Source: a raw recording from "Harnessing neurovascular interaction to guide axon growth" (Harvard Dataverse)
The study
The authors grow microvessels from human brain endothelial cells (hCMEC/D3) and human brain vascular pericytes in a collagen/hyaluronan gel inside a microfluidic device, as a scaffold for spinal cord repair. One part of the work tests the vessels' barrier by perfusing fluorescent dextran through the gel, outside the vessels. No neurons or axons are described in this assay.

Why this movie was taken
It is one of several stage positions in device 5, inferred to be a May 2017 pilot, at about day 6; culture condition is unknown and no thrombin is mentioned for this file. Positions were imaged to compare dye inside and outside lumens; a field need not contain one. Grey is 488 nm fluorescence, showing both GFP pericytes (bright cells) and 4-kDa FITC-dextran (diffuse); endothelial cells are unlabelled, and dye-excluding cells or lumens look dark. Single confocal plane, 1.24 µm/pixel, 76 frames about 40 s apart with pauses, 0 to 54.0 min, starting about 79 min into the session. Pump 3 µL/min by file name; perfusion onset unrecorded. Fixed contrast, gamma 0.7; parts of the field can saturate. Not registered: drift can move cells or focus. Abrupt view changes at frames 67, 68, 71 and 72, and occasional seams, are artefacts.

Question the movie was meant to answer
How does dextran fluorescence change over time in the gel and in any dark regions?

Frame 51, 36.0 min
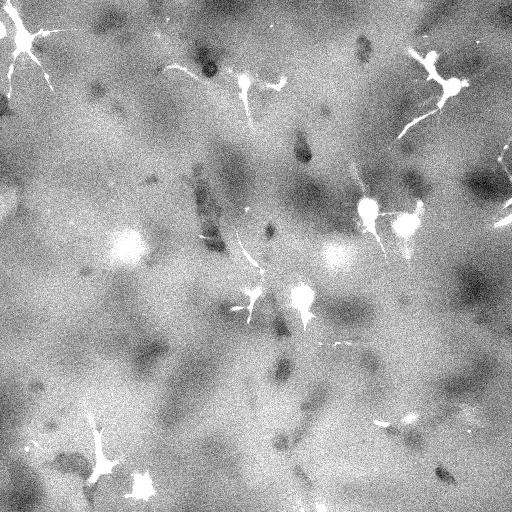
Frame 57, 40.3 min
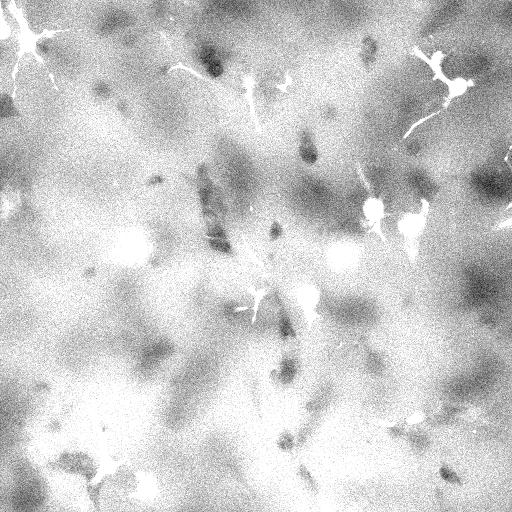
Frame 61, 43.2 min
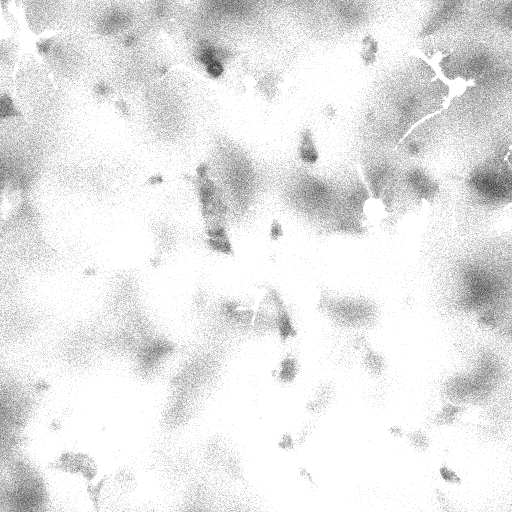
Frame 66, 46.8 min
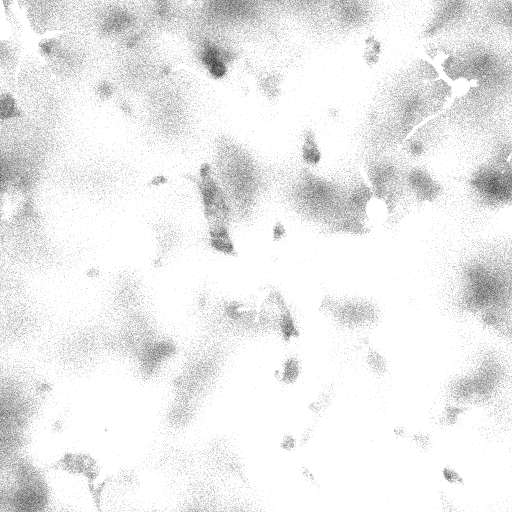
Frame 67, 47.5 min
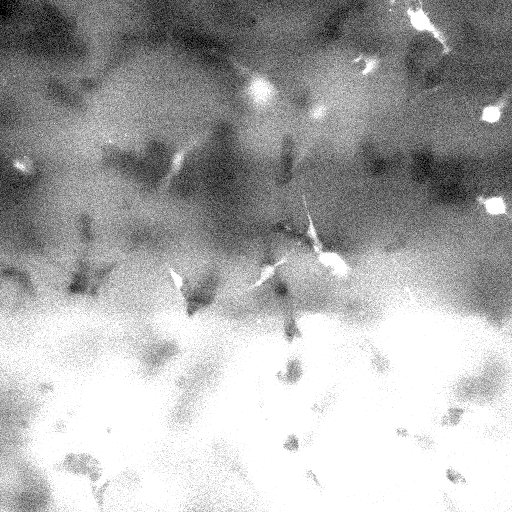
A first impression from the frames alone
Abrupt second phase of dextran loading that begins as the device shifts. Seen: after about 36 min of slow, nearly steady uptake, the matrix brightens steeply from about 38 min. The lower gel leads and the right side catches up later, and readable margins then level off. Earlier notes record that other positions in the device surged within about two minutes, and that the rise followed an imaging pause as the field began to shift. Established: diffusion from a constant source slows with time, so a late acceleration needs a changed supply, flow or path. Inference: a pump or tubing disturbance, a new leak path around or through the gel, or a fluid-pressure change that also deforms the gel. The different gains on the left and right argue against a simple change in lamp or detector gain.

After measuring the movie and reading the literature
Dye suddenly floods gel as device shifts
After nearly two hours of slow filling, dye in the gel of one device rose steeply in all four regions examined, just as or shortly after the device slid a few micrometres; cell brightness and image noise did not rise with it, so more dye really arrived, most likely through a disturbed fluid supply, although the cause was not recorded.

First, what is missing: no pump log, pressure trace or second long device exists here, so the cause is untested. What is counted is one event, in 4 of 4 positions of one device.

The gel had taken up 4-kDa dextran slowly for almost two hours when, at session 117 min (movie 38 min), loading rose 7-13-fold over the rate just before. In the main field the lower left led and the upper right followed within 0.6 min. Half the field then saturates, so its plateau is mostly unreadable. Uptake had already quickened 1.3-1.6-fold in 4 of 4 fields after an earlier pause, so the change is not wholly abrupt.

The brightening is dye. Pericyte GFP shares the channel and serves as a standard: its excess rose less than the surrounding matrix in 26 of 28 unsaturated objects in three fields; 2, both in field 02, rose slightly more. Noise slope did not rise. A gain change is not supported. Focus moved slightly, which explains the scatter between objects, but dark texture stayed correlated.

The event belongs to the device. Three positions begin within about a minute; field 05 lags 1-4 min, with a front crossing at 2.3-3.5 um/s. That is near the paper's 3 um/s interstitial velocity, but diffusion may contribute, so it is not a flow measurement. Uptake then flattens. Dimmer tiles gained more in 3 of 4 fields but not in field 05, so filling towards the inlet concentration is plausible, not shown.

The device shifted about 3 pixels in all four fields. Brightening came in the first shifted frame in two fields and later in two, never before. Other shifts brought no surge, and neither did the nominal 1 to 3 uL/min change, so motion alone is not sufficient. A pump or tubing change, cleared blockage, refreshed dye or gel-edge leak remain possible. Breaks between files beside the event hint at an operator; that is inference.

Dark cells or lumens followed the matrix with little lag (13 of 15 within 0.2 min), though slightly more steeply than before in 17 of 19. Haze can give this; I make no barrier claim. A permeability estimate across this interval would be distorted.

Two short movies of another set decelerate smoothly. The paper passages read describe nothing like this. The nearest paper opened, on slow syringe-pump response in PDMS chips, makes an ordinary technical explanation likely. Interest is low.

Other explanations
1. Laser or detector gain: tested and not supported (26 of 28 GFP objects; noise slope; delayed front in field 05). 2%. 2. Focus shift to a brighter layer: focus did change a little (individual GFP objects dim or brighten), but dark texture stays correlated at 0.92-0.95 in field 17 and 0.92-0.97 in field 02, and the larger late slide brings no rise. 4%. 3. Stronger dye (new syringe): 15%; dimmer-gains-more in 3 of 4 fields argues mildly against, field 05 does not. 4. Faster flow from pump, tubing or cleared blockage: 43%. 5. Gel-edge leak, detachment or crack: 30%; no crack seen in 4 fields, edges not imaged. 6. Cell-driven change: 3%; near-synchronous over positions, but dark-object slopes rose slightly in 17 of 19. 7. Passive diffusion from a constant source: rejected by the late acceleration (established). Remaining 3%: unknown. 4 against 5 cannot be tested here.

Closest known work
Nearest opened: PMC10673418 (passages): syringe-pump perfusion of compliant PDMS chips takes seconds to hours to steady; same class of supply transient, but no gel, no late surge, no shift. PMC7617951 (passages): flow across collagen gel depends on downstream resistance; deliberate change. PMC8969162 (passages): interstitial flow speed from a moving dye front; aortic wall. PMC9964747 (passages): bubbles interrupt perfusion; no dye surge. PMC6379421 (passages): same assay, event not described in passages read. Left as new: only a record of one such disturbance in this gel assay, with GFP as internal standard.

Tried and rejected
First GFP measurement used the wrong shift sign; redone. Boxes meant for two defocused blobs in main missed them (negative excess); discarded, so main has no reliable GFP standard of its own. Local x-shift falls from top to bottom in most post-onset frames in all four fields; motion during raster scanning or real shear explain it equally, so no gel strain claimed. A high pre-surge slope in field 17 at 94 min comes from one seam frame, 23. No lumen-leak claim. Field 05's 128-133 min slope of 1.42/min includes seam frame 197; without it the post-126 median is 0.24. Eight searches: no report of this event in titles and openings returned.
COULD RAW-DATA HANDLING PRODUCE IT? Display contrast is fixed and gamma undone; saturation hides the plateau in main but not the onset. Files are joined across pauses (109.6-111.6, 115.8-116.6 min) near the event, so a setting changed between files was the main worry; but the rise continues within single files over many frames and GFP does not rise with it. A single plane cannot show where the dye entered. Frames 67 and 71 are spliced planes and were excluded.

